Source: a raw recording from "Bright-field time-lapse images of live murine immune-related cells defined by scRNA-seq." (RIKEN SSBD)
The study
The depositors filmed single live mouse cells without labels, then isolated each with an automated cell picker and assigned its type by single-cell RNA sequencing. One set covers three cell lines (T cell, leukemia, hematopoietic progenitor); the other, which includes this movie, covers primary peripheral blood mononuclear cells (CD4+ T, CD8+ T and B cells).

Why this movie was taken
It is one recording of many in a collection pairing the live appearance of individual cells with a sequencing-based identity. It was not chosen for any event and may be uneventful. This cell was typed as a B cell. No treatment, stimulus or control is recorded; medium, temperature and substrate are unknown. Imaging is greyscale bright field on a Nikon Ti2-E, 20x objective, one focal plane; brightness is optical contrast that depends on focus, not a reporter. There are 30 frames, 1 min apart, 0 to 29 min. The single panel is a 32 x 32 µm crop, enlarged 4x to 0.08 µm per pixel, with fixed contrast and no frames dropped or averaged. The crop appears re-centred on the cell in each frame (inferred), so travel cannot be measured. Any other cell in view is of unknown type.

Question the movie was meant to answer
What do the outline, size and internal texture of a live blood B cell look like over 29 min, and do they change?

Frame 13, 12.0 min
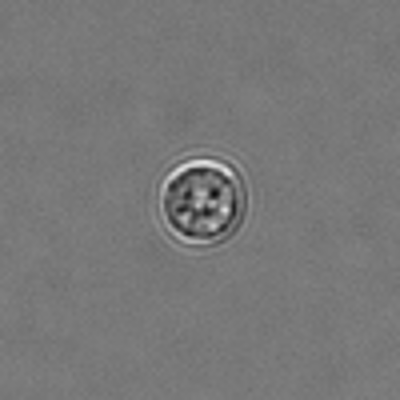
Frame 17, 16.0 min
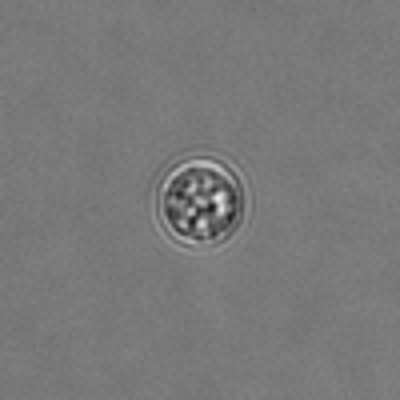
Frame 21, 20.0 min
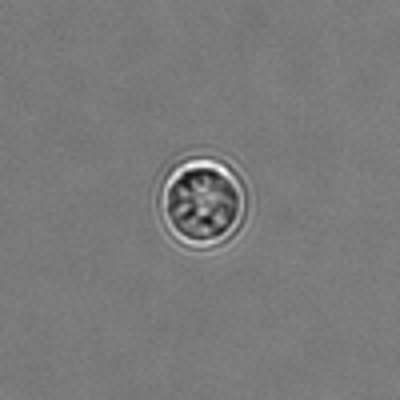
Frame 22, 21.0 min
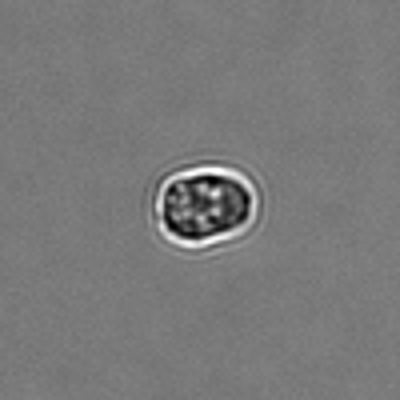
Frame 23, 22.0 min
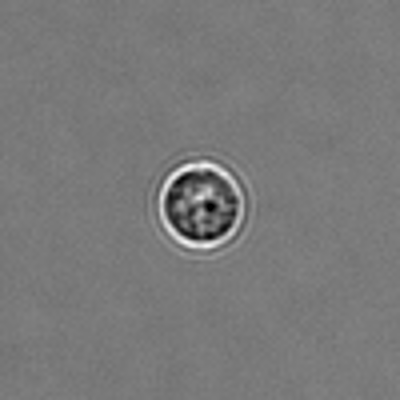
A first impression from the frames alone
One sector of the leading edge is disturbed again and again from well before the cell loses its roundness. Seen: a small dark feature abuts this sector at 11 min. A smooth crescent lies there at 14, 15 and 17 min, a very dark crescent at 19, a short spike at 24, and a corner with a projection at 26. A ruffled or interrupted tip at 27 is close by, then a pale crescent at 28 and a dark spot with a broken rim at 29. The notes treat these mostly as separate events. Inference: a structure fixed to a freely tumbling sphere should appear in all directions, so repeated return to one sector suggests a front held in the frame of travel. A thin protrusion largely outside the focal plane could mean the cell was weakly polarised, perhaps crawling, while its body still looked round. Caveats: the features differ in form, some coincide with weak rims and defocus, and the sector was recognised afterwards.

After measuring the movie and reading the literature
Moving round B cell, edge marks on one flank
In one blood B cell, eye-scored edge marks in six of 21 still-round frames all fell on the lower-right flank, to one side of its direction of travel, but an automated measure confirmed only two of them, and passive drift or optics could explain much of the pattern.

The tests this claim most needs are missing or unfavourable. No contact or actin image exists, no cell with a changing heading was blind scored, and no second reader marked the frames. An automated rim measure peaks in the sector in only 2 of frames 12-30, no more than chance, although it is swamped by the bright top crescent and rear knobs. A smooth-crescent measure is negative.

What can be seen is this. The crop follows the cell, but a faint fixed background does not, and matching it gives the path: about 220 µm down and 37 µm right, 7.9 µm/min, almost straight. A dark particle in frames 5-7 shifts with the background, so it is stuck and the cell moves. I shuffled and rotated all 30 frames and marked edge irregularities by eye. Clear marks were found in 11 of 30 frames, 9 of them between 4° and 60°, mean 43° (p=0.0009). In the 21 round frames there were 6 clear marks, all in that range (p=0.0006), 45° to one side of the heading. Blinding was partial. Late marks alone do not cluster, and one, at 23 min, lies on the opposite side. Marks are no tighter relative to heading than to the image.

The strongest marks are the bump at 11 min, which is not passed debris, and the very dark crescent at 19 min. The faint crescents at 14-17 min coincide with weak rims and may be defocus; they are a few native pixels wide. Re-centring and enlargement should not favour one side. Knobs at 24, 26 and 29 min lie behind the cell in 3 of 3 frames scored.

Is it an early crawling front? All 5 moving cells opened went net down and right, 3 of them almost straight, on different plates. One B cell covered nearly 200 µm mostly as a smooth sphere. Drift or tilt is a likely contributor (inference). A freely rolling cell should not hold its marks to one side, so some organisation is plausible, but its cause is untested. Of the 2 other moving B cells scored blind, neither repeats the pattern cleanly: one has loosely front-biased irregularities plus rear-flank crescents, the other marks mainly before or early in travel. The stationary B cell had one mark in 10 frames.

In print, spherical CLL B cells can already carry polarised surface markers (PMC7010256). What would be new is only a live, time-ordered example in one mouse B cell. No source paper was found. The observation is partly confirmed for this one cell; whether it means weak polarity while round cannot be told from these data.

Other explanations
1) Passive drift or rolling, with marks that are blebs or a tether and no cell-made front while round (about 30%). For: 5 of 5 moving cells go net down-right (about 54-81°), 3 of 5 with straightness 0.95-0.97, on different plates; plate4_89 moves 6.8 µm/min, mostly as a smooth sphere. Against: free rolling should not hold marks to one sector. Compatible with the leading explanation.
2) Optics: uneven illumination and defocus weaken the lower-right rim (about 25%; chiefly frames 8 and 15-18). For: the top crescent is image-fixed in frames 1-11; rims are weak in frames 15-18; clustering is as tight in image coordinates. Against: crescents are on different sides in plate3_70 and plate4_89; optics alone does not make the bump at frame 12, spike at 25 or broken rim at 30.
3) Scoring bias or chance (about 5%): one partly blinded reader.
4) Passed debris: excluded for frame 12; not decided for frames 20 and 27, where the predicted position falls on or beside the cell.
Processing: 4x bicubic enlargement of 0.32 µm pixels means the faint crescents are a few native pixels wide and can carry ringing; re-centring is a shift, not a rotation, and no frames were averaged, so neither should create a one-sided mark. A single focal plane can: defocus is rival 2. One-minute sampling cannot show whether a mark persists between frames.

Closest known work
Nearest opened: PMC7010256. Cultured human CLL B cells include a round-but-polarised class (CXCR4 and CD50 asymmetric in spherical cells; 12.8% and 5.2% in two control cultures), and shape-polarised cells move faster than round ones. Same: B-lineage polarity can exist without a polarised shape. Differs: leukaemic human cells, markers by imaging flow cytometry, no time order in one cell. What is left as new: only a time-ordered, label-free example in one primary mouse B cell, if the marks are polarity at all.
PMC10651737 (opened, a check, review): under flow, lymphocytes crawl up- or downstream depending on integrins; downstream crawlers have detached fronts and adherent rears. No flow is recorded here.
PMC9627044 (opened): mouse B cells in lymph node average 7.9 µm/min, the same speed but in tissue.
PMC2276041 (abstract only): polarisation at the onset of T-cell migration.
PMC5614560 (abstract only): lamellar pseudopods of neutrophil-like cells by lattice light sheet.

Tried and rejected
Automated rim residual with first-harmonic model, then with movie-median removal: supports only frames 12 and 20. Smooth-sector and granule-offset measures: no support in frames 12-21; a fixed smooth direction appears even in the stationary cell (R=0.61). Passed debris: rejected for frame 12. 'Travel cannot be measured': overturned. Stage drift: rejected in frames 5-7. Not done: second reader; blind scoring of the CD4 and CD8 cells; any contact or actin image.

